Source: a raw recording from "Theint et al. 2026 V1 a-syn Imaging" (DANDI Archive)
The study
Lewy body dementias involve alpha-synuclein aggregates in cortical neurons and impaired visual perception. Thy1-jRGECO1a mice were injected in primary visual cortex (V1) with alpha-synuclein fibrils that seed aggregates, or a control solution, and imaged awake through a cranial window over the following months.

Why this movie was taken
It is one of many recordings of spontaneous and visually evoked activity, not chosen for what it shows. Awake, head-fixed mouse, upper layers of V1, 3 months after injection; the file does not say which injection. Two-photon imaging of jRGECO1a, a red calcium indicator that brightens in neurons and their processes when they fire; it does not report aggregates. Left: fluorescence, fixed contrast. Right: same field, dF/F against each pixel's 30th percentile, black 0% to white +60%; faint flickering grain is photon noise. By protocol, gratings in one of 8 directions drifted for 1 s with 3 s gray between, shown to the opposite eye; onsets and directions are not in the file. 150 frames, 0.4 s apart (4 raw frames averaged), 0 to 59.6 s, from a longer recording. Pixels 1.1 µm, each panel about 0.41 mm wide. Rigidly aligned; motion in depth remains, bleaching uncorrected.

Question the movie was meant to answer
Which neurons and processes change in fluorescence during grating presentation, when, and how strongly?

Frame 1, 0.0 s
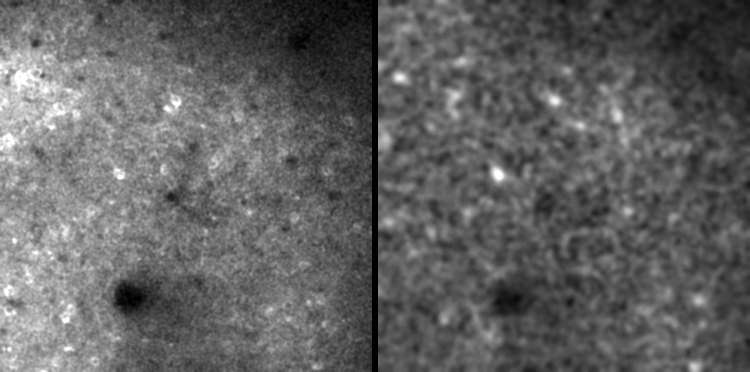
This is a thin optical slice through the upper layers of mouse V1, where pyramidal cell bodies sit in a dense felt of dendrites, axons and synapses, the neuropil. The Thy1 promoter drives jRGECO1a mainly in excitatory neurons. Somata appear as small rings because the indicator fills the cytoplasm and largely spares the nucleus, while unresolved processes form the haze between them. The large dark patch low in the tissue is probably a blood vessel in cross-section, which carries no indicator.

When a neuron spikes, calcium enters through voltage-gated channels and the indicator brightens. In other Thy1-jRGECO1a mice the signal after a grating halves in 0.1 to 0.2 s [PMC6181368]. Many V1 neurons prefer particular edge orientations or directions, so each grating should recruit its own sparse subset, on top of drive from locomotion and arousal. In the wider study, the question is whether seeded alpha-synuclein aggregates disturb this activity; this animal's injection is unknown.

At this moment the whole patch is active: neuropil stands about 20% above baseline almost everywhere, less over the vascular patch. One soma left of centre is at the top of the dF/F range, and a member of a cell pair nearer the top and a cell in the bright cluster at the edge are close to it, while most ringed cells do not stand out. A single frame cannot say whether this firing is spontaneous or visually evoked.

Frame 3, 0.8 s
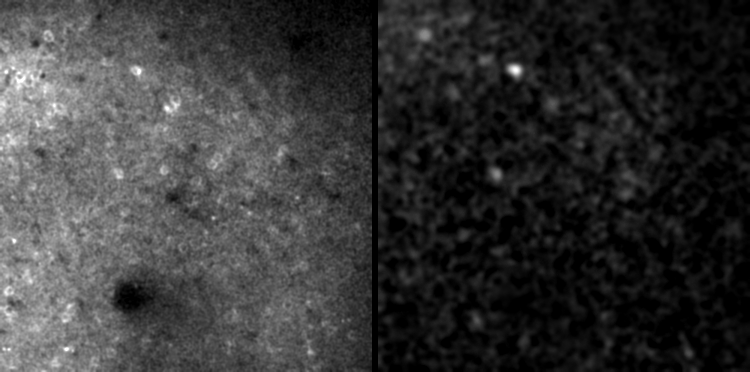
Activity falls across this patch of cortex while one neuron newly fires. The neuropil, raised by about 20% at 0.0 s and slightly more at 0.4 s, drops to within about 4% of baseline by 0.8 s. The raised signal was weaker over the dark, probably vascular patch, which fits calcium in densely packed axons and dendrites better than stray screen light. Such a broad fall could follow the end of shared visual or arousal drive, and one 0.4 s step is long enough for jRGECO1a to lose most of its signal. Some ringed somata now stand out differently, so a shift in imaging depth may add to it.

The soma left of centre and the active member of the pair are both bright at 0.4 s, then fade, probably as calcium is cleared after spiking slows. A soma above and to the left of the pair stands clear of its surroundings only at 0.8 s, against the general decline, so it probably just fired. Without stimulus times, none of this can be assigned to a grating.

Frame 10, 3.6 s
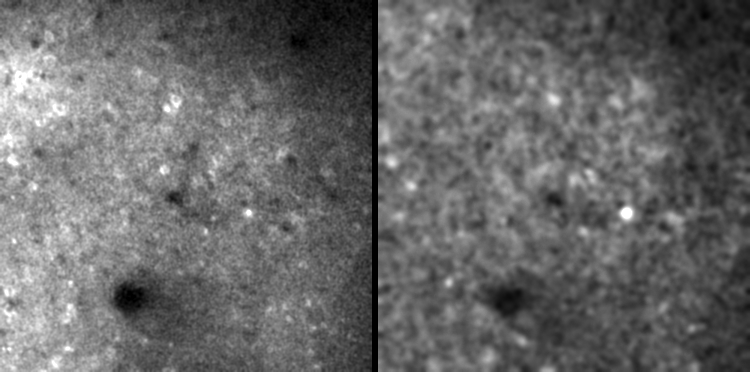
The cortical patch goes from quiet, scattered activity to a broad rise by 3.6 s. The neuropil is near baseline at 1.2 s, rises to about 11% at 1.6 to 2.4 s, settles by 3.2 s, then brightens to about 22% almost everywhere within one 0.4 s step. The vascular patch again lags, as expected if calcium rises in many axons and dendrites at once. Shared visual or arousal drive could do this, and the roughly 4 s spacing from the first raised episode fits the grating cycle, but one repeat is weak evidence.

A compact soma or process right of centre is now strongest, and a member of the cell pair is bright too. Before this, different cells brightened in turn. The clearest was a neuron beside the left cluster, which peaked at 2.0 s and faded in steps through 2.4 and 2.8 s, as calcium clearance after a burst predicts.

The soma that had probably fired at 0.8 s was back at the level of its surroundings by 1.2 s, a fall within the reach of jRGECO1a decay. Some somata look different at 3.6 s, so motion in depth may still contribute to the turnover.

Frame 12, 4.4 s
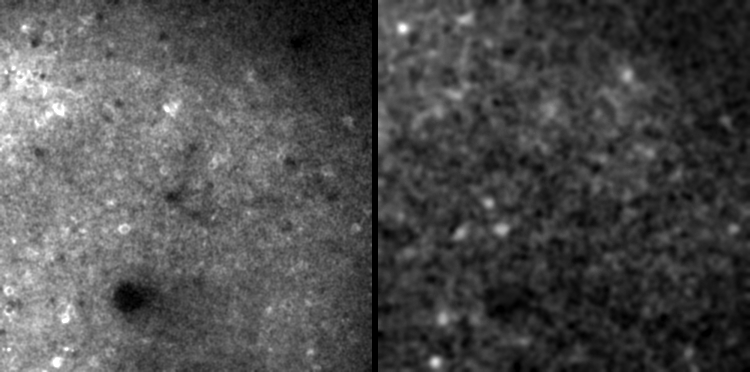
The broad rise peaks at 4.0 s, about 24% above baseline, and has lost half its strength by 4.4 s. Many somata brighten with it. A ringed soma left of centre, above the vascular patch, jumps to the top of the dF/F range at 4.0 s and is still moderately raised at 4.4 s. The neuron low and left of the vascular patch, the lower of two touching rings, also peaks at 4.0 s and keeps standing out from its surroundings at 4.4 s. Both fit a burst of spikes followed by calcium clearance. Two small neighbours of the first soma also stay above background, and one soma in the upper left corner stands out only at 4.4 s, so the decline is not uniform.

As at 0.0 to 0.8 s, the neuropil stays high for about two frames and then falls, roughly 4 s after the earlier fall. A visual drive of about 1 s repeating every 4 s would produce this. The strongest spot right of centre fades in steps, from 64% at 3.6 s to 37% and 18%, as clearance predicts. Other ringed somata come into view there, so depth motion may explain some of the turnover.

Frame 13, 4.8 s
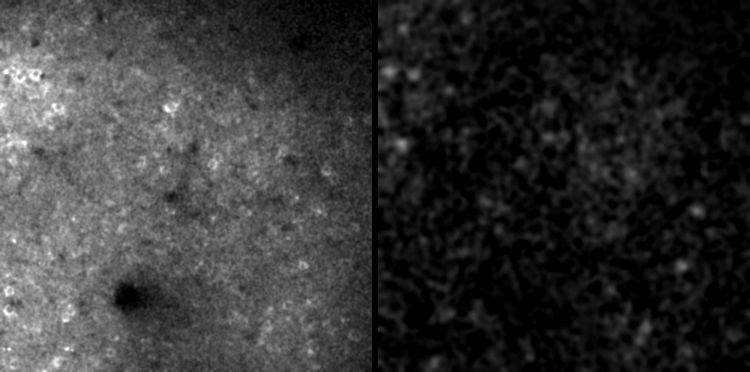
The neuropil completes its return to baseline at 4.8 s, ending the second broad episode. It falls in two steps, from about 24% at 4.0 s through 12% at 4.4 s to 3%, as expected if shared drive wanes and calcium is then cleared within a few tenths of a second.

The change in somata argues for depth motion as well. The ringed neuron above the vascular patch disappears, along with its two small neighbours and the faint elongated processes, probably dendrites or axons, seen in the upper left at 4.4 s. Meanwhile rings sharpen in the left cluster and others appear on the right, with only modest dF/F rises. Cells firing in turn could produce some of this, but such coordinated replacement more likely means the slice moved to slightly different tissue. The cell pair stays visible, so the shift is probably small. I would not count the newly visible cells as responders.

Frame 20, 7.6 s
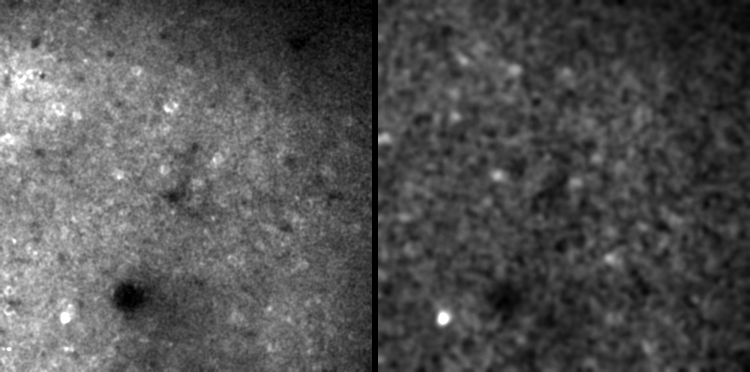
The cortical patch enters a third broad episode at 7.6 s, when neuropil brightens to about 14% almost everywhere but rises less over the vascular patch. The preceding lull is quiet, apart from weak one-frame rises at 5.2 and 6.0 s and a faint rise on the right at 7.2 s. This onset comes 4.0 s after the last, strengthening the case for the grating cycle, though stimulus times are still needed.

Two neurons make better candidates for real firing than the earlier turnover. A soma near the centre, above and to the right of the one active at 0.0 s and a faint ring at 4.8 s, jumps to the top of the dF/F range at 5.2 s and is a dim ring again by 5.6 s. It fires outside the broad episodes, so probably spontaneously. The neuron low and left of the vascular patch, already bright at 4.0 s, brightens strongly again at 7.6 s with the neuropil, as a cell recruited by the grating would. A small lower-right soma stays raised from 5.2 to 6.0 s.

The left cluster blurs and other somata appear at 7.6 s, so depth motion probably still contributes.

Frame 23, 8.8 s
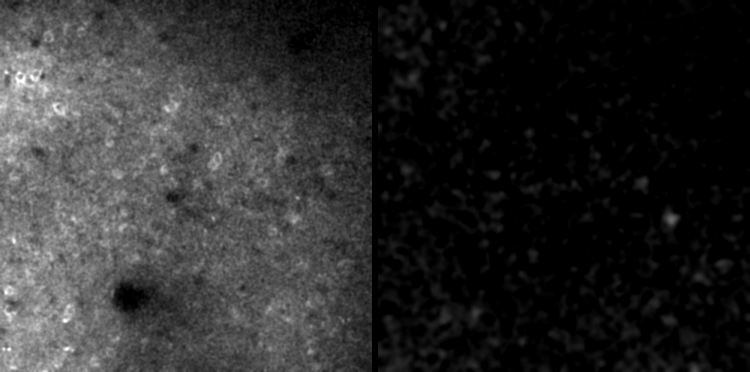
The third broad episode ends, and two neurons peak at different times within it. The neuron low and left of the vascular patch stays very bright through 8.0 s, is only moderately raised at 8.4 s, and is a ring near baseline by 8.8 s. Because the cell stays visible as its signal falls in steps, calcium clearance after a burst explains it well, making this the best candidate response so far. The soma left of centre that was active at 0.0 s instead builds from 7.6 s to a peak at 8.4 s, perhaps through later or continued firing.

The neuropil remains raised, though declining, through 8.4 s, roughly matching a 1 s grating, then drops to or below baseline almost everywhere by 8.8 s. The end of shared drive can explain that fall, because jRGECO1a decays well within one 0.4 s step. Rings sharpen in the left cluster and an oval ring becomes clear right of centre without a matching dF/F rise, so depth motion probably contributes. The soma left of centre falls from its peak to a faint ring in one step, which clearance alone could do.

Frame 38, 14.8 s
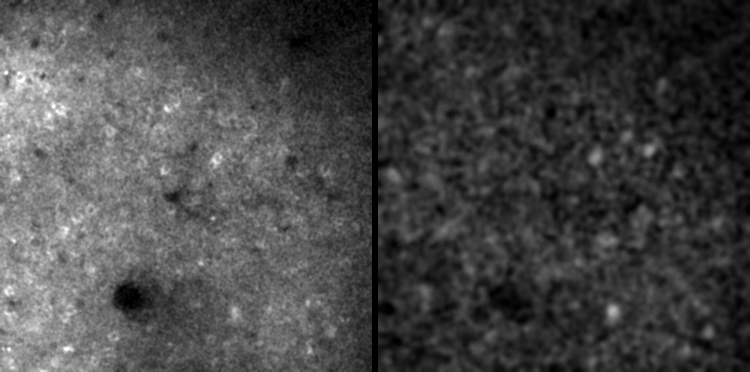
The neuropil keeps only a blurred version of the roughly 4 s rhythm. It is moderately raised at 9.2 and 9.6 s, low at 10.4 s, mildly raised from 11.2 to 12.8 s, below baseline almost everywhere from 13.2 to 14.0 s, and raised again at 14.8 s. The earlier onsets predicted a grating response near 11.6 s. The mild plateau spans that time, and the neuron low and left of the vascular patch rises modestly at 11.6 and 12.0 s, but the plateau starts early and outlasts 1 s. The rises at 9.6 and 14.8 s do not fit. Arousal or movement, acting on neurons or shifting the slice, could explain them.

Different neurons brighten against this background. A soma at the lower left edge is very bright at 9.6 s, and two somata near the centre are raised then and gone by 10.8 s. A soma just below the cell pair is weakly raised at 10.8 s and much stronger at 12.8 s, alongside a ring to its right and a thin, probably dendritic process. All are back near baseline by 13.6 s, so calcium clearance and depth motion are hard to separate.

The oval ring right of centre, in view at 8.8 and 13.6 s without a dF/F rise, brightens moderately at 14.8 s, probably from real firing.

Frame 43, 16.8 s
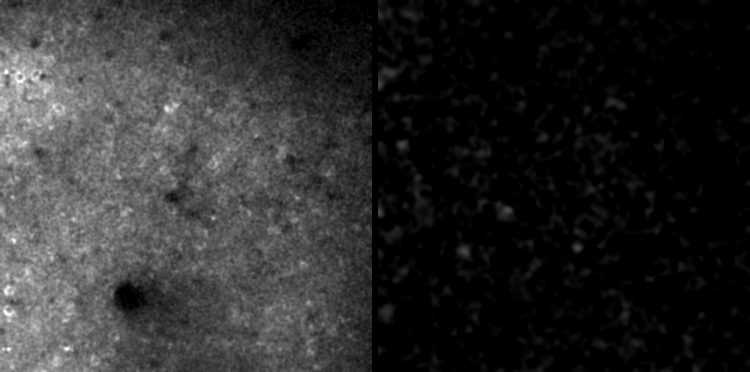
The oval-ring neuron right of centre gives the clearest firing event so far. Moderately raised at 14.8 s, it reaches the top of the dF/F range at 15.2 s, is only weakly raised at 15.6 s and is near baseline by 16.0 s. Its ring stays visible throughout, so a spike burst followed by calcium clearance explains this better than the cell leaving the slice. Its rise starts about 0.8 s before the 15.6 s onset that a 4 s cycle predicts, so it probably began during gray screen and is not a simple grating response.

Other neurons peak around it: a soma at the left edge rises at 14.8 s, peaks at 15.2 s and has faded into its surroundings by 15.6 s, and a member of the cell pair is bright at 15.6 s. A soma far to the right is bright only at 15.2 s, so it is less certain. The neuron low and left of the vascular patch rises modestly again at 16.0 s.

The neuropil stays raised through 15.6 s, weakens at 16.0 and 16.4 s, then falls to or below baseline almost everywhere at 16.8 s. Waning shared drive may explain the gradual part, but rings sharpen again in the left cluster, so depth motion probably contributes to the last drop.

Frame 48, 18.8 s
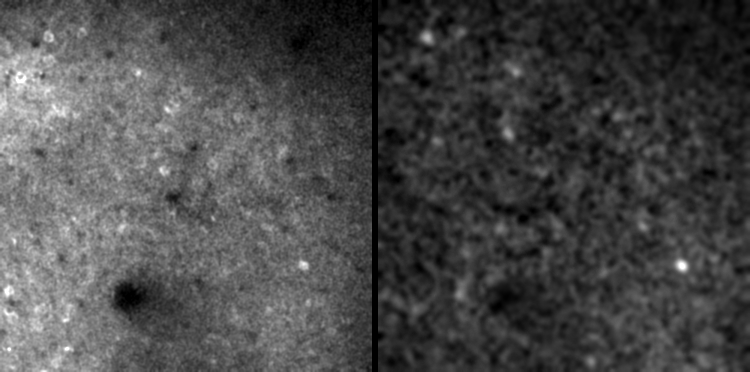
The neuropil swings from a weak rise to a deep lull and back, and one neuron stands out at the end. The neuropil is mildly raised at 17.2 and 17.6 s, below baseline almost everywhere at 18.0 and 18.4 s, then clearly raised at 18.8 s, less so over the vascular patch. Just before that rise, one small soma right of the left cluster brightens modestly at 18.4 s while its surroundings stay low.

At 18.8 s a compact soma on the lower right reaches the top of the dF/F range within one frame. Only a faint spot lay there at 16.8 s, so it probably fired, but its decay must confirm this.

The protocol's 4 s spacing puts the next onset near 19.6 s, so this rise starts about 0.8 s early, as the one at 14.8 s did. Arousal or movement ahead of the grating could explain it. An upper-left ring appears at 17.2 s, disappears, and returns at 18.8 s as the left cluster changes, suggesting the slice revisits a depth. Yet the left-cluster rings persist through the drop at 18.0 s, so depth motion alone explains that fall less well.

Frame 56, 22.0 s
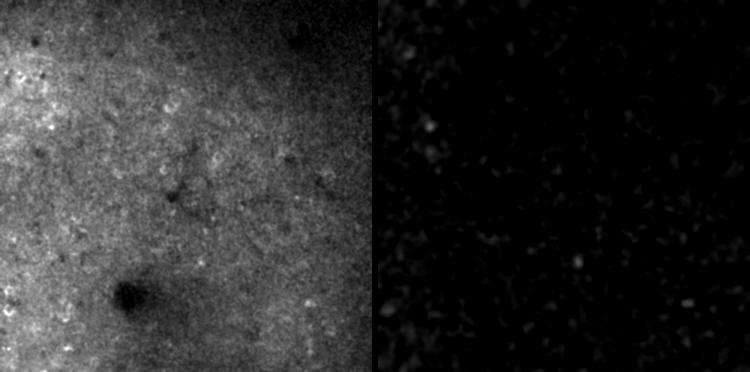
The cortical patch passes from a broad rise into a lull. The neuropil is highest at 19.2 s, weaker at 20.0 s, slightly higher at 20.4 s, then falls sharply at 20.8 s, most on the lower right. After a small recovery at 21.2 s, it lies below baseline almost everywhere at 22.0 s, less deeply than at 18.4 s. The modest rise at 20.4 s falls within the window of the predicted 19.6 s onset, but the peak at 19.2 s precedes it. The upper-left ring is gone by 21.6 s and the left cluster blurs, suggesting depth motion contributed later.

Two neurons fire clearly at 19.2 s. A ringed neuron in the left cluster nears the top of the dF/F range and is again a ring near baseline at 20.0 s. A soma far to the right reaches about 50% and fades in steps through 19.6 and 20.0 s. The soma left of centre rises modestly at 20.0 and 20.4 s. A small lower-right soma brightens from 20.0 to 20.4 s and is near baseline at 20.8 s, a fall that calcium clearance could produce.

The compact soma from 18.8 s falls most of the way to its surroundings by 19.2 s. That is fast but possible for jRGECO1a, so firing and a brief pass through the slice remain open.

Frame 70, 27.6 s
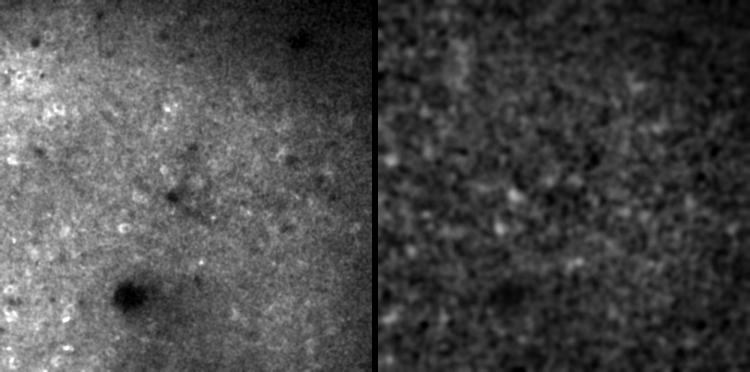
The neuropil alternates between rises and lulls while different neurons take turns brightening. It is mildly raised at 22.8 and again at 24.0 and 24.4 s, low at 24.8 s, moderately raised at 25.6 s, especially at the lower right, low again at 26.8 s, and broadly raised at 27.6 s. The rises at 24.0 and 27.6 s fit a 4 s grating cycle. The 25.6 s rise does not, and its unevenness suggests depth motion.

At 24.0 s several somata are bright together. The best firing candidates are the upper-left ringed neuron, already modestly raised at 22.8 s, and the neuron low and left of the vascular patch, which fires again close to a predicted onset. Both stay bright at 24.4 s and their rings remain visible near baseline at 24.8 s, as calcium clearance predicts. The oval-ring neuron right of centre, in view at 24.8 s without a rise, then brightens moderately at 25.6 s, off the cycle.

From 26.0 to 27.2 s a tiny spot right of the vascular patch, probably a process seen end-on, brightens while surrounding neuropil falls. It was present at 22.0 s, so either local calcium or focus could explain this. Two somata near the centre are modestly raised at 27.6 s.

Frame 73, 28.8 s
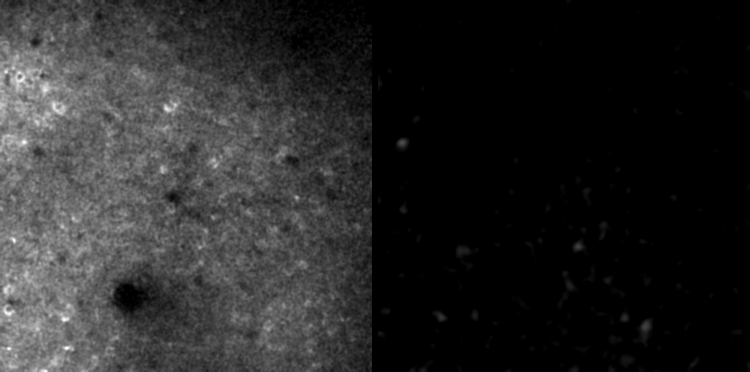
One neuron gives a clear firing event as the broad episode ends. The neuron low and left of the vascular patch, a ring at 27.6 s, reaches the top of the dF/F range at 28.0 s, remains bright at 28.4 s and is again a ring near baseline at 28.8 s. Because its ring stays in view, a spike burst followed by calcium clearance is likely. It is the same lower ring of a touching pair that brightened at 4.0, 7.6 and 24.0 s, all close to multiples of 4 s apart, which makes grating drive a good explanation.

The neuropil stays raised through 28.0 s, weakens at 28.4 s and then falls below baseline almost everywhere at 28.8 s. Waning shared drive and fast indicator decay can explain the fall, while the undershoot and the sharpening of rings in the left cluster suggest that depth motion adds to it. The two near-central somata raised at 27.6 s have faded by 28.4 s.

At 28.8 s a small left-edge soma is modestly raised against the fall. It was also visible as earlier episodes ended, at 4.8 and 24.8 s, which favours a change of focus over firing.

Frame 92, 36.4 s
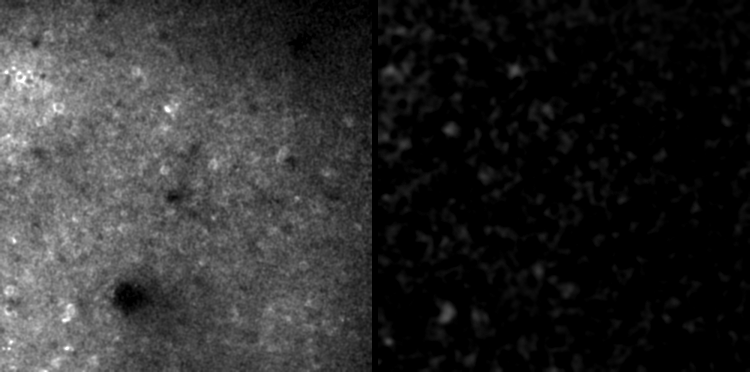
The cortical patch shows two broad rises at the times a 4 s cycle predicts, with others between them. The neuropil lies below baseline through 29.6 s and rises briefly at 30.0 and 30.8 s. It is raised again at 31.6 and 32.0 s, low by 32.8 s, briefly raised at 33.6 s, low at 34.0 s, raised at 35.6 s and just below baseline by 36.4 s. Continuing the cycle from 27.6 s predicts onsets near 31.6 and 35.6 s, so gratings could drive those two rises. The rises at 30.0 and 33.6 s need another cause, such as arousal or movement.

Neurons take turns here too. A left soma is bright at 30.8 and 31.2 s. The soma left of centre rises modestly at 32.0 s, and a member of the cell pair at 32.4 s and again at 35.2 s. Because the pair is in view before and after, firing is likely. The tiny process right of the vascular patch brightens from 34.4 to 35.2 s, as does a soma to its right at 34.8 s. The process is visible at 34.0 s with little rise, but focus could still contribute.

The neuron low and left of the vascular patch rises again at 36.0 s. At 36.4 s its touching upper neighbour brightens instead, which explains the altered outline.

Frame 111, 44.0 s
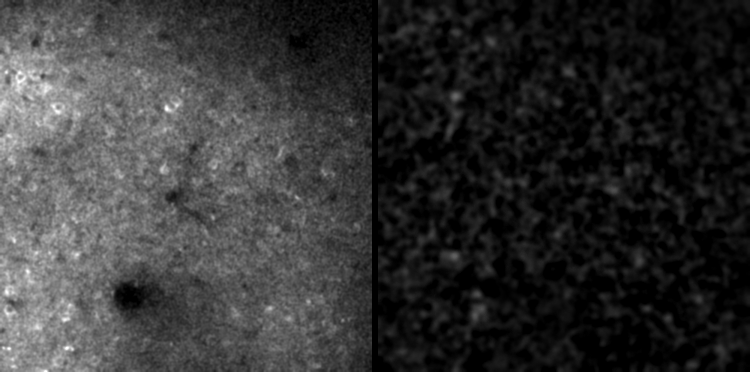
Two neurons that fired earlier respond again during this stretch. The neuron low and left of the vascular patch, faint at 38.8 s, begins to rise at 39.6 s, brightens strongly at 40.0 and 40.4 s and is a dim ring by 40.8 s. Its events now cluster near multiples of 4 s from 4.0 s onward. The soma left of centre follows, peaking at 40.4 s, and the ringed neuron beside the left cluster brightens at 40.0 s. Rings are visible before and after, favouring real firing.

A left-edge soma is very bright at 38.4 and 38.8 s, off the cycle. A far-right soma is bright only at 42.8 s, so it is less certain.

The neuropil is well below baseline at 37.2 s, briefly raised at 38.0 s, low at 38.8 s, mildly raised at 39.6 and 40.4 s, far below baseline at 41.6 and 42.0 s, and mildly raised at 42.4 and 43.6 s. The rises at 39.6 and 43.6 s match the predicted onsets. That at 43.6 s recruits no strong somatic firing and is fading at 44.0 s. Slow bleaching or drift over the minute probably deepens these later lulls. By 44.0 s a dark branched line near the centre, probably a capillary, is clearer than at 36.4 s. Because a vessel carries no indicator, this supports a small depth shift.

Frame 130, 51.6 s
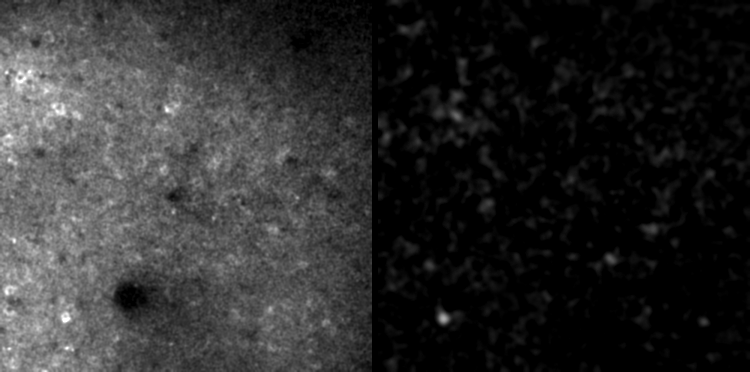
The neuron low and left of the vascular patch adds two more events, making it the most consistent repeat responder. It is a ring near baseline at 44.0 s, brightens at 48.0 s, is a dim ring again by 48.8 s and brightens strongly at 51.6 s. With its earlier events, this strengthens the case for drive near multiples of 4 s. It shows no clear rise at 44.0 s, which could reflect direction preference or variable firing. It fires at 51.6 s while surrounding neuropil is low, so its signal is not just the shared rise.

Other neurons fire off the cycle. A near-central soma brightens at 45.6 s while neuropil is below baseline and fades by 46.4 s, so it probably fires spontaneously. Two somata on the left brighten together at 49.6 s, and the soma above and left of the cell pair at 49.2 s, each for one frame, so depth motion remains possible. The ringed neuron beside the left cluster peaks at 48.0 s with its ring visible before and after, so a spike burst is likely.

The neuropil is far below baseline at 45.2 s, rises to a broad peak at 47.6 s, the predicted onset, and is low again at 48.8, 50.0 and 50.4 s with a weak rise at 49.6 s.

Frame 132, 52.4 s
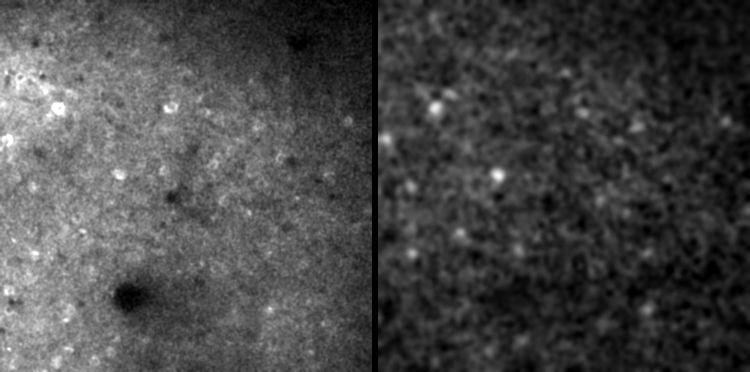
The patch enters another broad rise as one active neuron quiets and others take over. The neuropil goes from just below baseline at 51.6 s to about 9% above it almost everywhere at 52.0 s, less over the vascular patch, and stays up at 52.4 s. This falls close to the 51.6 s onset predicted by continuing the 4 s cycle from 27.6 s, so grating drive is likely.

The neuron low and left of the vascular patch fades to a weakly raised ring at 52.0 s and to local background by 52.4 s, against the rising neuropil, as calcium clearance after a burst predicts.

The ringed neuron beside the left cluster, the one that peaked at 48.0 s, is a good firing candidate: its ring is visible at 51.6 and 52.0 s before it brightens strongly at 52.4 s. The soma left of centre is brightest, at both 52.0 and 52.4 s. It is the cell that was active at 0.0, 8.4 and 40.4 s, each time close to the cycle, so it is probably a second repeat responder. Its ring was hard to see at 51.6 s and many dim rings appear at 52.0 s, so depth motion may have helped reveal it.

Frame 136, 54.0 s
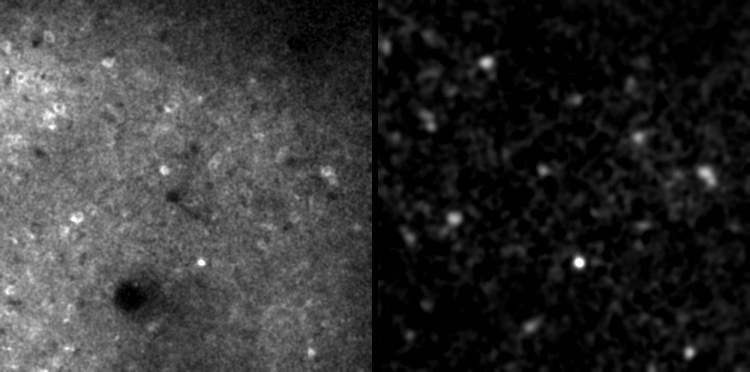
The ringed neuron beside the left cluster completes a clear firing event, and a different set of neurons follows. This neuron, bright at 52.4 s, reaches the top of the dF/F range at 52.8 s, remains bright at 53.2 s and is a ring near baseline by 53.6 s. Its ring stays in view, so a spike burst and calcium clearance are likely. The soma left of centre vanishes by 52.8 s, through decay or because it left the slice.

A near-central soma brightens at 53.2 s and peaks at 53.6 s. A ringed neuron on the left and a soma near the upper edge join it at 53.6 s, and all three are fading at 54.0 s. Their peak comes about 2 s after the predicted 51.6 s onset and coincides with a small neuropil rise, so direct grating drive is doubtful.

A tiny spot right of the vascular patch, the earlier process, brightens steadily from 52.8 s through 54.0 s while neuropil stays within a few percent of baseline. Other fine structure across the field changes at the same moment, and the dark capillary-like line sharpens again. The slice has therefore probably moved, which brings the process into focus. Extra calcium in it is possible but not required.

